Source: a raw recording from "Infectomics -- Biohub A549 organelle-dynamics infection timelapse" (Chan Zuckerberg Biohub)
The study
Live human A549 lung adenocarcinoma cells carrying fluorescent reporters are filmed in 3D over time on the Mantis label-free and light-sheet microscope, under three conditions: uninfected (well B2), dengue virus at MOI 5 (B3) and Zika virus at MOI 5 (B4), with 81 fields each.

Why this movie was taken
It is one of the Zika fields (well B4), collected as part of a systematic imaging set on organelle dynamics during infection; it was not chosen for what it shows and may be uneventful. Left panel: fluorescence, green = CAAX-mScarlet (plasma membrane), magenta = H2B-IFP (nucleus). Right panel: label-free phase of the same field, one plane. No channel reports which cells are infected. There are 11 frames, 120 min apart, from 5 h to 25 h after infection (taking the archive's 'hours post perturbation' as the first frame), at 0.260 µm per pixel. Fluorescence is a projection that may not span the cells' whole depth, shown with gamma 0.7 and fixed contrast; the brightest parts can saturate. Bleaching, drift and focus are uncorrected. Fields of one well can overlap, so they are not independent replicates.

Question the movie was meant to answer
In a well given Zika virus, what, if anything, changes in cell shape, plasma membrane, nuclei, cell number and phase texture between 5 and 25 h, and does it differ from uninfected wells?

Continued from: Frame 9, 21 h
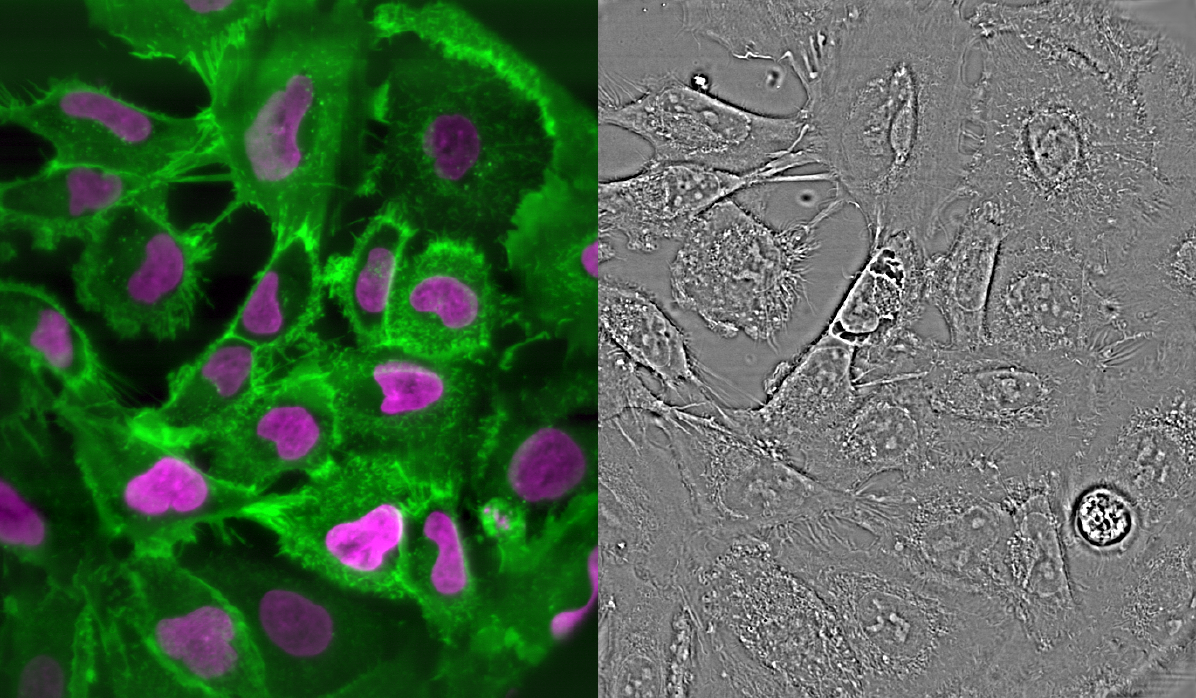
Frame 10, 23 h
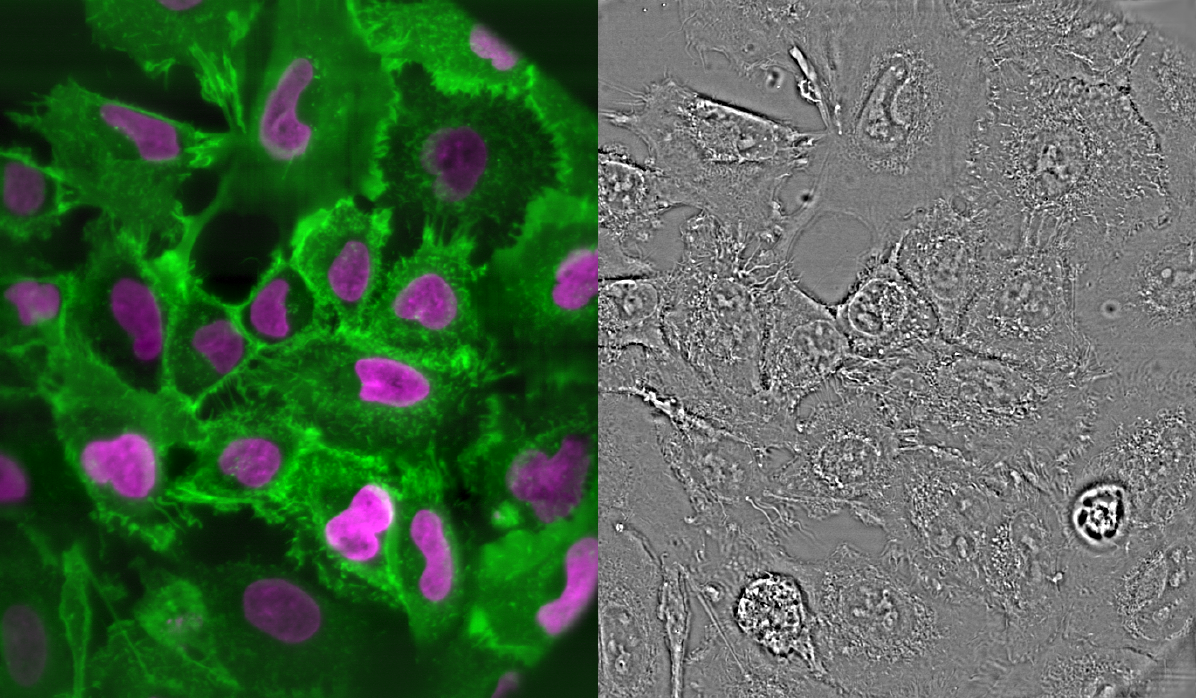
The upper-left cell that crawled away by 21 h now adjoins the pair again: its nucleus has moved about 13 µm, partly toward them, and the lower cell of the pair has moved up beside it, leaving the gap smaller and bounded by smooth, taut edges. The teardrop-nucleus cell has lost its strongly refractile pockets and stays attached, so whatever made them was reversible. Its nucleus is now a crescent around membrane-marker puncta, probably clustered endosomes; a Zika factory could lie there too, but nothing labels one.

A second cell has rounded to about 20 µm near the bottom, where a spread cell's mottled nucleus lay at 21 h. It trails a process and fibres, probably left by retraction. Its coarse, lumpy interior and mere specks of H2B-IFP suggest early death, but mitotic rounding with chromosomes outside the projection is possible, as at 15 h.

The earlier corpse has shrunk slightly and become irregular. Its H2B-IFP has almost gone while a patch of membrane marker remains, consistent with chromatin loss from a disintegrating body rather than one simply lifted out of the projected depth.

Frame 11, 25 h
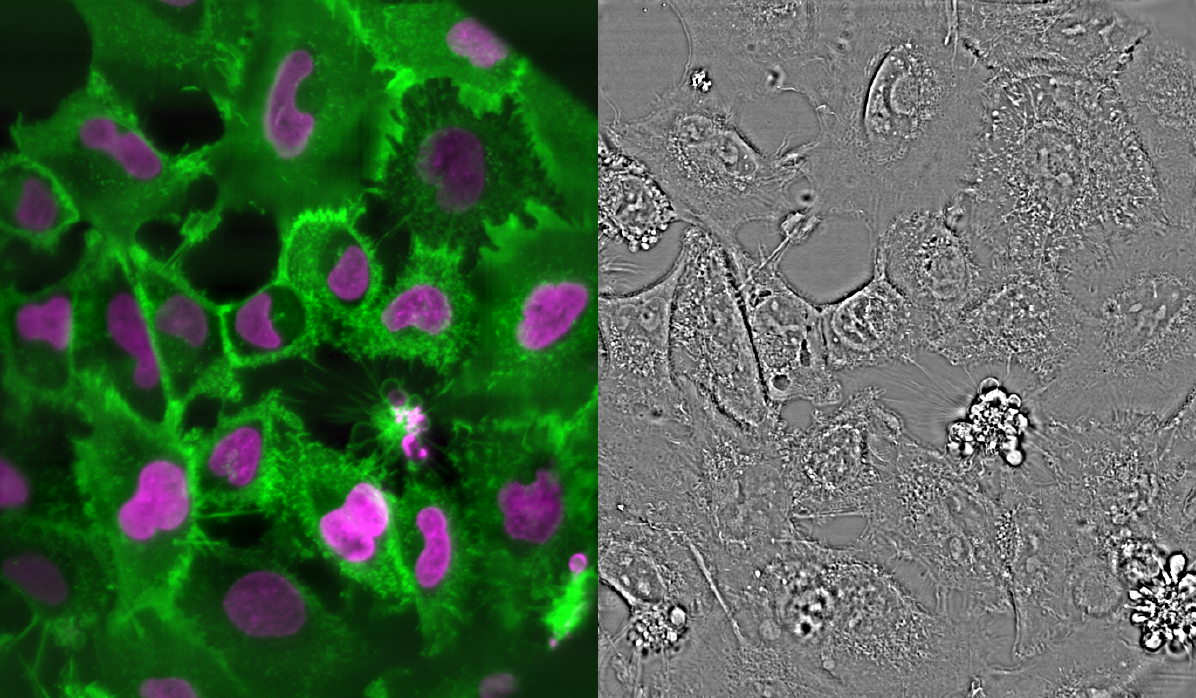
Apoptosis has probably now taken at least two more cells within two hours. The spread cell with the notched, strongly H2B-IFP-labelled nucleus has collapsed into a 20 µm cluster of blebs holding dense chromatin clumps. Its retraction fibres radiate across the gap it left, so it was attached until recently. A bright, elongated nucleus at the lower right edge has likewise given way to a blebbing cell with chromatin scraps. Caspase-driven contraction and DNA breakdown would produce both pictures.

The cell rounded at 23 h is gone without recognizable daughters, and a spread neighbour's lamella now covers its site. A smaller blebbed body without H2B-IFP about 27 µm away, or coarse refractile granules about 10 µm from the site, may be its remains. This favours death over mitosis without proving it.

Most survivors remain spread with intact nuclei. The crescent nucleus still cups a rounded, puncta-containing zone, and a neighbour's nucleus is now more indented. Zika replication vesicles cluster on one side of the nucleus in most infected A549 cells by 24 h (PMC13288479), but organelle crowding gives similar shapes in uninfected cells.

The late deaths fit Zika cytotoxicity, although no label shows that the dying cells were infected.

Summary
A549 cells crawl by pushing out actin-driven ruffles, gripping through adhesions and contracting their rear. From 5 to 13 h they repeatedly changed polarity, contracted and re-spread, while the sparse field filled toward a looser or tighter sheet. Visible nuclei, including those cut by the edge, rose from about 13 at 5 h to about 23 at 25 h. Immigration contributed, and division probably did too: a cell rounded at 15 h, and by 17 h four small, daughter-like cells had appeared while a large round nucleus had gone, which fits two divisions, but no chromosome separation was captured.

Nuclei changed shape throughout, and several became deeply indented beside membrane-marker puncta, though some recovered. The first clear death came at 19 h, when one cell broke into blebs with fragmented chromatin; by 21 h its remains had become a smooth sphere, probably through secondary necrosis. At least two more cells had blebbed by 25 h, leaving dense chromatin pieces or scraps. Most survivors stayed attached and spread, with intact nuclei.

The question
Within this field, cell density and contact increase between 5 and 25 h, and clear apoptosis-like death appears at 19 and 25 h. Nuclei with an indented outline rose from about 15% of those measured at 5–11 h to 38% at 19–25 h. CAAX-mScarlet shows continuing ruffling and contact remodelling without an obvious shared membrane defect. Phase texture becomes strongly refractile in dying cells and reversibly in one living cell at 21 h, with no widespread vacuolation.

Three uninfected fields give a limited comparison. They also show crawling, filling-in, juxtanuclear puncta, rounding followed by daughters, and indented nuclei (18–50% at 19–25 h by the same rough measure, against 29–57% across three Zika fields), so none of these is specific to Zika here. Blebbed or spherical corpses with broken H2B-IFP are what differ: they appear from 15 or 19 h in all three Zika fields, and none was found in the uninfected ones. That fits Zika cytotoxicity, and infected A549 layers begin to fail at around 24 h in other work (PMC9431523). But this is one well of each, with few fields that are not independent replicates and no infection label, so a well effect or chance remains possible.

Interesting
1. Some nuclei wrap around a juxtanuclear zone, clearest in crescent nuclei at 19–25 h. Zika replication vesicles cluster on one side of the nucleus in A549 cells (PMC13288479), but crowded endosomes and Golgi, cytoskeletal force or recent division could give the same shape, and uninfected cells show it too. The shape is certain, its cause is not. Staining for double-stranded RNA, Zika NS3, Golgi and centrosomes, with blinded scoring in B2 and B4, would separate these.

2. Death was scattered: attached neighbours survived beside fragmenting cells. Uneven infection, cell-cycle state or protective signalling could explain this. I am confident of the fragmentation, less so of caspase-driven apoptosis. A live caspase-3/7 sensor with a viral reporter, plus a caspase inhibitor, would test whether infected cells or bystanders die.

3. Compact shapes had different fates. The dome cell at 11 h probably re-spread, the cell rounded at 15 h probably divided, and the one rounded at 23 h probably died. Imaging every 5–10 min through the full depth, with a cell-cycle reporter, would distinguish contraction, mitosis and early death.

